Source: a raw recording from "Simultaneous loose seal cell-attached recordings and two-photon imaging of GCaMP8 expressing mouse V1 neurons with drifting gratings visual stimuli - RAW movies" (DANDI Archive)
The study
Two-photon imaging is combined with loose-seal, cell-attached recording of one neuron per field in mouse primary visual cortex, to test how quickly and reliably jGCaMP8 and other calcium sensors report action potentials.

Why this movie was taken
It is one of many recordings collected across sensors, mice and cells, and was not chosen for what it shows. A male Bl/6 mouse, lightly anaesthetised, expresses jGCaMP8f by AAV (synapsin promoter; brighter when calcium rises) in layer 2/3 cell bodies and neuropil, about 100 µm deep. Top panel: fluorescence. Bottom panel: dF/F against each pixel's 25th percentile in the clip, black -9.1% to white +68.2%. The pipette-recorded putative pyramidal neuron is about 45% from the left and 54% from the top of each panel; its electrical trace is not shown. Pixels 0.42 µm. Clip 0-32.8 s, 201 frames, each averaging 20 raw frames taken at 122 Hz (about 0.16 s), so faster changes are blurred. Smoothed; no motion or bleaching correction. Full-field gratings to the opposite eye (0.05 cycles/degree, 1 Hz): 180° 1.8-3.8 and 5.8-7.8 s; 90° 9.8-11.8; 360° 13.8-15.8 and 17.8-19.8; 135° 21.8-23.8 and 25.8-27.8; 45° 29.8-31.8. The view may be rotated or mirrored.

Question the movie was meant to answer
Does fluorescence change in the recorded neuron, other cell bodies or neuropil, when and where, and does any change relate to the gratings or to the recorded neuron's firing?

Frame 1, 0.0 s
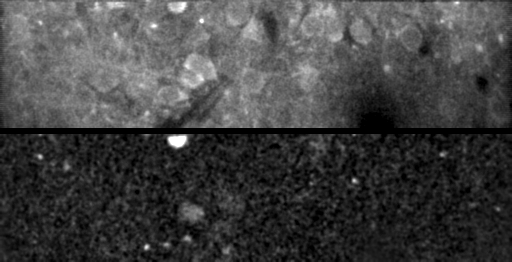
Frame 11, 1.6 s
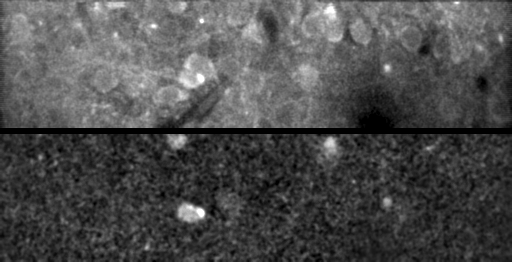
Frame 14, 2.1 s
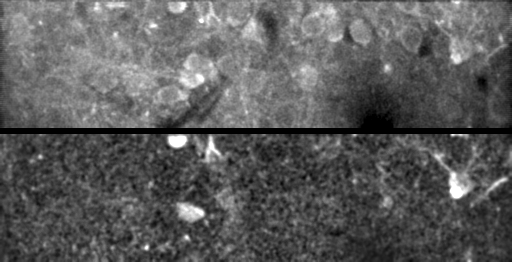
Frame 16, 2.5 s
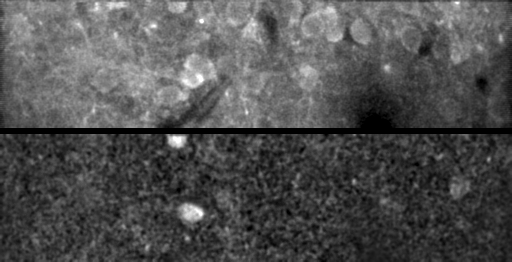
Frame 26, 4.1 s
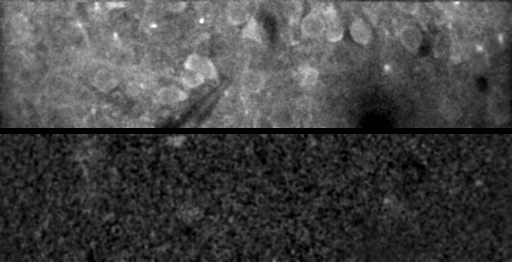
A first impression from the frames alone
Scattered puncta rise and fall with the edge soma and may be boutons of its local axon. Seen: several puncta are raised at 0.0 and 0.8 s, faint or absent at 1.6 s, raised again at the same places at 1.8 and 2.1 s, fading at 2.5 s and gone by 2.8 s. The edge soma follows much the same sequence: saturated, dimmed at 1.6 s, saturated again, then declining. The notes treat the puncta as unrelated spontaneous spots. Inference: they may be boutons of this cell, or of a cell firing with it, spread across the field. Widely scattered boutons and sustained firing would fit a local interneuron, which the synapsin promoter also labels, but cell type is not shown. Against it, the puncta are not evident at 4.6 or 5.6 s, when the soma is moderately active. A shared focus change in the first seconds is the main alternative.

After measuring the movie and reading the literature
Scattered axon-like spots flash together
In one recording of mouse visual cortex, ten tiny spots scattered over 0.19 mm brighten and fade nearly together, as release sites of one nerve fibre might, but two of their five later flashes occur without a matching rise in the bright edge cell suggested as their owner.

What could not be tested comes first. No fibre links the dots, the field appears in no other movie opened, and the 122 Hz data were unavailable, so whether these are boutons of one axon is inferred.

Release sites of thin cortical axons can show as isolated dots when the fibre fires. The first reader proposed that dots flashing in the opening seconds belong to the bright cell cut by the upper edge.

The dots are real. Five main puncta, 1.2-2.1 µm across, rise by 34-61%, dip near 1.5 s, recover at 2 s and fade by 3 s. A search without chosen positions returned them plus five fainter ones, spanning 194 µm. They flash again in five smaller events the stills missed.

Could processing make this? Each frame averages 20 raw frames, which hides lags under 0.16 s and can make separate cells look simultaneous, but cannot create dots or join distant ones. I measured the fluorescence panel, so the dF/F baseline is not the source. The excerpt starts at recording onset, so the slow early decline may be an onset effect. Tiny image shifts do correlate with the puncta early (0.72 and -0.61), against my reading; removing them leaves pairwise r 0.78 of 0.89, and steady bright spots stay flat.

Ownership by the edge cell is partly upheld and partly contradicted. It shares both early peaks and three of five later events. Two of five, at 9.7 and 25.1 s, come without its rise. The 25.1 s event survives dropping any punctum (p 0.0027 or less), and the fainter five, not used to find it, reach their maximum of the last 127 frames there. Conversely, at 4.4-4.9 s the cell is strongly active (z 16.7) while the main five stay at 2.0 and the fainter five at 0.45. The edge cell is thus not a sufficient linear source; non-linear sensitivity could still hide a link.

Nor does the recorded pyramidal cell or any of eight gratings account for them.

After removing edge soma, bright soma, neuropil and displacement, mean pairwise r is 0.64 early but only 0.26 and 0.16 later. I favour one or a few co-firing axons of an unseen cell, at 65%; many separate cells in a shared state remain possible.

A comparable set occurs in one of five other movies, less specifically; two apparent groups were motion.

The passages read of the source paper do not report this. The nearest opened paper, PMC13096637, already images boutons and their population coupling in superficial V1. What is left is one clear example and a visible candidate parent that does not fully match.

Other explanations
1. Boutons of the edge soma's own axon, about 15%. For: map r 0.87 at that soma; both large early peaks and 3 of 5 later events shared; best whole-clip match of the somata measured (r 0.71 in frames 25-201, bright soma 0.68); puncta decay somewhat faster, 0.57 s vs 0.74 s. Against: 2 of 5 events without it, and its rise at 4.1-4.9 s without them. Non-linear sensitivity, or a few spikes seen at boutons but not at the soma, could explain frame 154, less easily the silent puncta at 4.4-4.9 s.
2. Boutons of many separate cells sharing a network state, about 17%. For: bright soma and recorded-cell region are also raised early; 0.16 s averaging can make near-simultaneous cells look simultaneous; late residual r is only 0.16. Against: early residual r 0.64, neuropil not following.
3. Focus or brain motion in the first seconds, about 2%. For: the displacement correlation above. Against: sub-0.1 px size, stable bright spots, coherence after its removal, later repeats.
4. Axon of the pipette-recorded cell, about 1%. For: it fires at 0.3-0.4, 1.1-1.3, 1.9 s. Against: 2 of 2 later spike times (11.8, 20.8 s) bring no punctum rise, and 5 of 5 later punctum events lack its spikes.
Visual drive: in 8 of 8 gratings the puncta mean is no higher during the 2 s than before, to within 0.01 z.
High activity at recording onset might reflect laser onset or pipette handling; untested.

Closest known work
Nearest opened: PMC13096637 (passages): in vivo two-photon GCaMP6s of GABAergic axons and boutons in superficial mouse V1, including bouton population coupling and comparison within an axon. Same: single-bouton activity in V1 and its coupling to the region. Differs: structural marker, inhibitory-specific label, amyloid question. Left as new: only this instance, and the mismatch with one candidate parent soma.
PMC6664352 (opened, passages): review; bouton calcium reports axonal spikes, amplitude varies over 10-fold between boutons of one neuron.
PMC11069434 (opened, passages): ectopic axonal spikes of PV+ interneurons; relevant to rival 1 only.
PMC5792425 (opened, passages): bouton structure and GCaMP5 network activity in V1, not bouton calcium.
PMC8918919 (opened, keyword search without match): thalamic axons in V1, by its abstract.
PMC12488484 (abstract only): boutons on one corticostriatal branch can differ.
Grouping correlated boutons to one axon is general knowledge; its source paper was not found here.

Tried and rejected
- First multi-movie screen missed the known group, so its negatives were discarded; a check gave no output; a check recovers the known group.
- Groups in rec_15986838 and rec_15986847 rejected as motion (r with displacement 0.78-0.95).
- Spot I (311,49) rejected: uncorrelated in held-out frames.
- Deconvolving the edge soma worsened its match to the puncta (r 0.81 or less).
- Bright soma as owner: its 24.1 s event (z 8.1) has puncta at 0.0; held-out r equals the edge soma's (0.48 each).
- The 25.1 s map also shows a strong hit at (384,125) in the dark lower edge, not pursued.
- In rec_15986850 an edge-cut soma also rises with the spots at frames 179-182 (z 8-13); at frame 70, 11 of 12 spots exceed z 3 with that soma at 0.7. Other bright spots there rise as well (95th percentile z 5.7), so that group is less specific.

